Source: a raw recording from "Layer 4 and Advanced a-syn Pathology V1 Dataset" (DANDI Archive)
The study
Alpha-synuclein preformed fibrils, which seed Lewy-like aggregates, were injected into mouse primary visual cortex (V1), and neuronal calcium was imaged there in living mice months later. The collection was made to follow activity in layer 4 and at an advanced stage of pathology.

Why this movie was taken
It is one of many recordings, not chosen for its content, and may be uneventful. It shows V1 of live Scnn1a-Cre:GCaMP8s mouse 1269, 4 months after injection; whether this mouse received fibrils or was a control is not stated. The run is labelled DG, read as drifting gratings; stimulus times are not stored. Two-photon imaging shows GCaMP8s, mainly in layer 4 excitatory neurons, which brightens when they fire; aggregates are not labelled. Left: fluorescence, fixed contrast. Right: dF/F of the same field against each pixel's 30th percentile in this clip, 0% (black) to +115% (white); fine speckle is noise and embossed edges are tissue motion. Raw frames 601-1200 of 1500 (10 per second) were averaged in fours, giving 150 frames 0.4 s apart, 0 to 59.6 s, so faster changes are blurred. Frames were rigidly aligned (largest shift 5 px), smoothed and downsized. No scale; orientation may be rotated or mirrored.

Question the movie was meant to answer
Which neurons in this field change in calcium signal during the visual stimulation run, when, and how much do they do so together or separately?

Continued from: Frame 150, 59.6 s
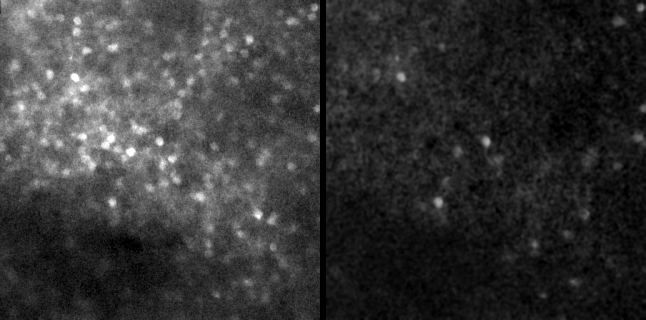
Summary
Layer 4 excitatory neurons receive visual input from thalamus and excite one another and layer 2/3. Spiking admits calcium that brightens GCaMP8s; when firing slows, clearance dims it. Here a sustained active state, with about 16 of roughly 100 responsive somata raised at a time, gave way after 17 s to a sparse one averaging about three. At 0 s four central neighbours were raised together, but they separated within 2 s. One central neuron then dominated from about 1.2 to 10.8 s, overlapping an upper-band and a dim-zone-margin neuron. Scattered cells followed, including a sparser-band pair near 16–17 s. An edge soma, bright from the start, had dropped by about half at 22 s and was rising again at the end. The network nearly fell silent at 30.4 and 33.6–34.4 s. One central neuron fired strongly from 39.6 to 42.4 s, before another lull. From 52 s small groups alternated, several of them re-recruited earlier cells. A diffuse signal, probably visually driven neuropil, collapsed about every 4 s throughout.

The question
The movie answers this largely for timing and co-activity, but not for tuning. Beyond the shared diffuse signal, cells fire mostly separately: pairwise correlation of fast changes averages 0.34 for whole somatic signals but 0.02 once the local surround is removed. About 3.5% of pairs still exceed 0.4, against 0.7% after random time shifts, so small co-active sets exist, such as the central neuron at 39.6–42.4 s with a sparser-band cell and a far cluster, or the border soma and a left-side cell at 56.8 and 59.2 s. The diffuse signal rises and falls together across the field, by the same fraction of brightness even in the cell-poor zone. The clip-based baseline can hide lasting activity. Without stimulus times, repeats or treatment, individual grating responses, tuning and pathology effects cannot be assigned.

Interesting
1. The diffuse signal has a strong 4.0 s rhythm, with smaller half-cycle dips; this one period holds about a fifth of its fast variance. Five drifting-grating runs of this dataset, including this one, show a 4.0 s component, whereas one spontaneous run does not. It is therefore most likely paced by the stimulus, and its scaling with tissue brightness argues against monitor light. I am fairly confident of the rhythm and moderately of its cause. Neuropil in layer 2/3 responds reliably to gratings and is coherent over at least 200 µm [PMC5519560]. Test it by stimulus alignment and imaging with the monitor on but the eye covered.

2. Many cells fell quiet together after 17 s, although static structure stayed sharp. Arousal or a change in stimulus could cause this; bleaching is unlikely, since the diffuse signal recovered near 39 s. I am confident of the drop, not of the cause. Test it with running and pupil records.

3. Some neurons fired when diffuse signal was low or falling: one stayed bright through the 42.4 s collapse, one turned on at 54.0 s and one rose at 55.6 s. Selective input may recruit them without broad drive. I am fairly confident of this partial independence. Test it with neuropil-corrected traces and repeated stimuli.

4. One edge soma stayed bright for roughly 20 s, faded, then rose again at 59 s. Its recovery makes prolonged drive more likely than a lasting calcium-handling failure, but neither is shown. Follow the cell across sessions, with later aggregate staining.

